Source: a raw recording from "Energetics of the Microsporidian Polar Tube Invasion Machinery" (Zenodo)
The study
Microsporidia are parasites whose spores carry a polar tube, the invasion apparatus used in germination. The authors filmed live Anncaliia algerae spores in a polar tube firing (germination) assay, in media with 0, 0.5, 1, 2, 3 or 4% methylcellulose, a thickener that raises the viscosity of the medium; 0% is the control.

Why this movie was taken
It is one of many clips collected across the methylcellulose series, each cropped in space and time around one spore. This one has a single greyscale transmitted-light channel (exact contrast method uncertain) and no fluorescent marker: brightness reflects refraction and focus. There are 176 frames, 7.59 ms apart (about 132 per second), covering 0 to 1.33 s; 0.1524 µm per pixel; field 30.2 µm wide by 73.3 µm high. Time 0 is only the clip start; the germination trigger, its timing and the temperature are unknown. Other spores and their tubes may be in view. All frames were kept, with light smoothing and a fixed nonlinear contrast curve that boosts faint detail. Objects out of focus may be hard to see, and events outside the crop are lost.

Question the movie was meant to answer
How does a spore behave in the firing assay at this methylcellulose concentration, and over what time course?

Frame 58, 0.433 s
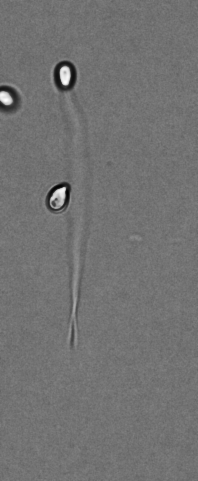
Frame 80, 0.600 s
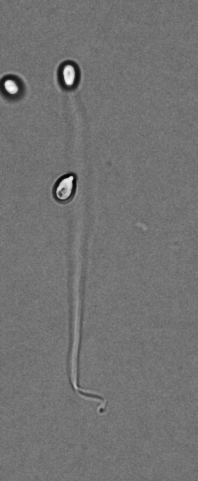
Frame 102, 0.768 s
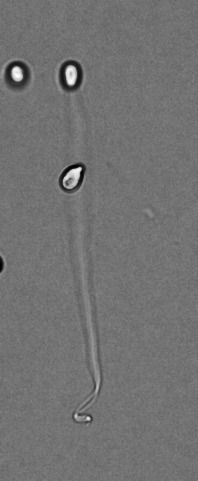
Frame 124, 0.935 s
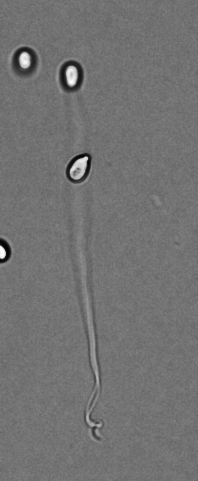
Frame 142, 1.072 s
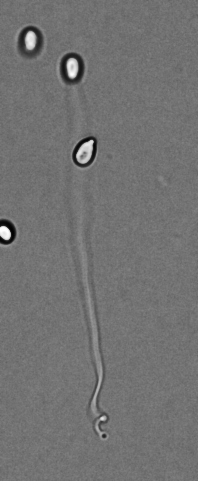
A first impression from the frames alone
The kinked tube end swings like a crank, as if the extended tube untwists by about half a turn. At 0.608 s the distal arm points to one side of the shaft. At 0.646 s it is strongly foreshortened and the shaft is blurred. By 0.684 s it points to the opposite side, and it keeps that side through 0.760 s. An arm rotating about the shaft's long axis would look like this: side, end-on, other side. That would be about 180° in roughly 75 ms, just as visible lengthening stops. The notes call it motion in depth with possible relaxation of bend or twist. A specific reading is that a tube stored as a coil leaves with residual torsion, which is released when the driving advance stops. Torsion is inference. In-plane bending, flow or a whole-shaft swing in depth could contribute.

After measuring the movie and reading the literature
Fired parasite tube's end swings round in depth
In five of six clips of microsporidian spores firing their thread-like infection tube, the already emitted last few micrometres folded or swung through depth, so the tube end is not always fixed in shape once it is out; whether stored twist drives this is untested.

Microsporidia infect by firing a long tube that turns inside out as it leaves the spore. Here the fired tube's bent end swings, and the question is whether stored twist is being let go. That cause could not be tested: the tube carries no marker, depth is not calibrated, and I did not time the swing against lengthening.

The swing itself is seen. I hand-read the kink and the next bend in each frame of one event. The arm between them turns from slightly below right, through pointing back at the spore, to the lower left: about 177 degrees in 76 ms and 232 degrees over frames 81-101, and it was already turning at frame 78. Projected length drops from 4.3 to 2.3 um and recovers, the kink becomes an end-on bright spot, and shaft, arm and hook differ in contrast sign, though the arm's sign is mixed at frame 98. Bystanders drift at about 6-12 um/s and the elbow reaches 129 um/s, so flow is not enough.

Could imaging have made it? The view is a single-plane projection. It distorts angles, so 177 degrees is a projected figure, and it hides whether the tube twists or merely bends. It cannot by itself make a still tube move. The clip is cropped but not averaged or straightened, and no frames repeat.

The first reader's crank about the visible shaft fails (1.38 um rms at best), as does a planar hinge (0.89 um). A cone about an axis 23 degrees from the optical axis fits to 0.08 um, but with a free phase per frame it is permissive. It supports turning about a piece of tube that points into depth, not torsion.

By eye, emitted tube folds or swings through depth in 4 of 5 other clips, so 5 of 6 in all; the one 0% clip coils instead. I claim nothing for 0% or above 1%. My calls of turning sense agree in five clips, but three are weak and some probes go against them, so I do not claim handedness.

The nearest paper opened, PMC7526891, describes the wavy tube and hooked end; what is left as new is the motion of that end. The source paper says the ejected shape "remains static", which these clips qualify for the distal end only. One older study was not available.

My judgement: a real three-dimensional swing, most likely elastic rearrangement of a curved tube, with torsion possible and unproven.

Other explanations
1. Release of stored or generated torsion (about 20%). For: rotation about a local axis fits 1 of 1 event traced. Against: no marker; bending alone gives the same pictures; the turn began before the proposed stop of the drive; emission appears to continue in several clips; the 0% clip shows no clear swing. Direct test cannot be run on these data.
2. Pure bending or writhing with no axial rotation (contained in the best explanation). For: shaft and arm counter-swing; 0.5% spore 5 folds from a loop to a hook. Nothing measured excludes it.
3. Growth alone, a fixed helix being added at the tip (about 10% as the full account). Against: kink and elbow appear to persist and move together in the main clip, and an arm goes from left to right in 1% spore 7. For: 0% spore 12 looks like this, and the elbow's identity through frames 89-92 is assumed.
4. Ambient flow or drift as the cause (under 5%). Against: about 6-12 um/s for bystanders versus up to 129 um/s. In the other clips bystanders look nearly still by eye; not tracked.
5. Tip contact with glass (about 10% as a contributor). Surface depth unknown; cannot be tested here.

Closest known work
NEAREST: PMC7526891 (opened by keyword). Same: A. algerae tube emerges wavy, possibly spiral; wave amplitude falls as cargo emerges; the fully fired distal end is curved into a hook; the stored coil is a right-handed helix. Left as new: the hooked end swings through depth before cargo emerges, more than half a turn in one traced event. No such swing was in the passages read.
PMC10942582 (source; opened by keyword): same assay; calls the ejected shape static.
PMC9205923 (opened by keyword): nematocyst tubules store twist and untwist during eversion. Same: an everting tube releasing twist. Differs: cnidarian, pleated tubule, untwisting imaged directly.
PMC10931468 (opened by keyword): abstract calls the stored tube spring-like; no rotation of the fired tube in passages returned.
PMC10468886 (opened by keyword): review; right-handed coil.
PMC10381864 (opened by keyword): no match.
Frixione 1992, cited in PMC7526891, was not found open and not read; an earlier description there is possible.

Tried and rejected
Rejected for the traced event: crank about an axis in the image plane (1.38 um rms at best; 1.96 about image-vertical) and planar hinge (0.89 um). Rejected as causes: repeated frames and drift. Failed: automatic thresholding of the tube when the shaft is out of focus, so points were hand-read. Unusable: the blank control point for 0.5% spore 5 (-18 at sigma 2, not truly blank). Not evidence: the screen sense of rotation, which differs between clips (clockwise in 0.5% spore 5, counter-clockwise in the main clip). Dropped as a finding: common handedness in five clips, because three of the calls are weak.

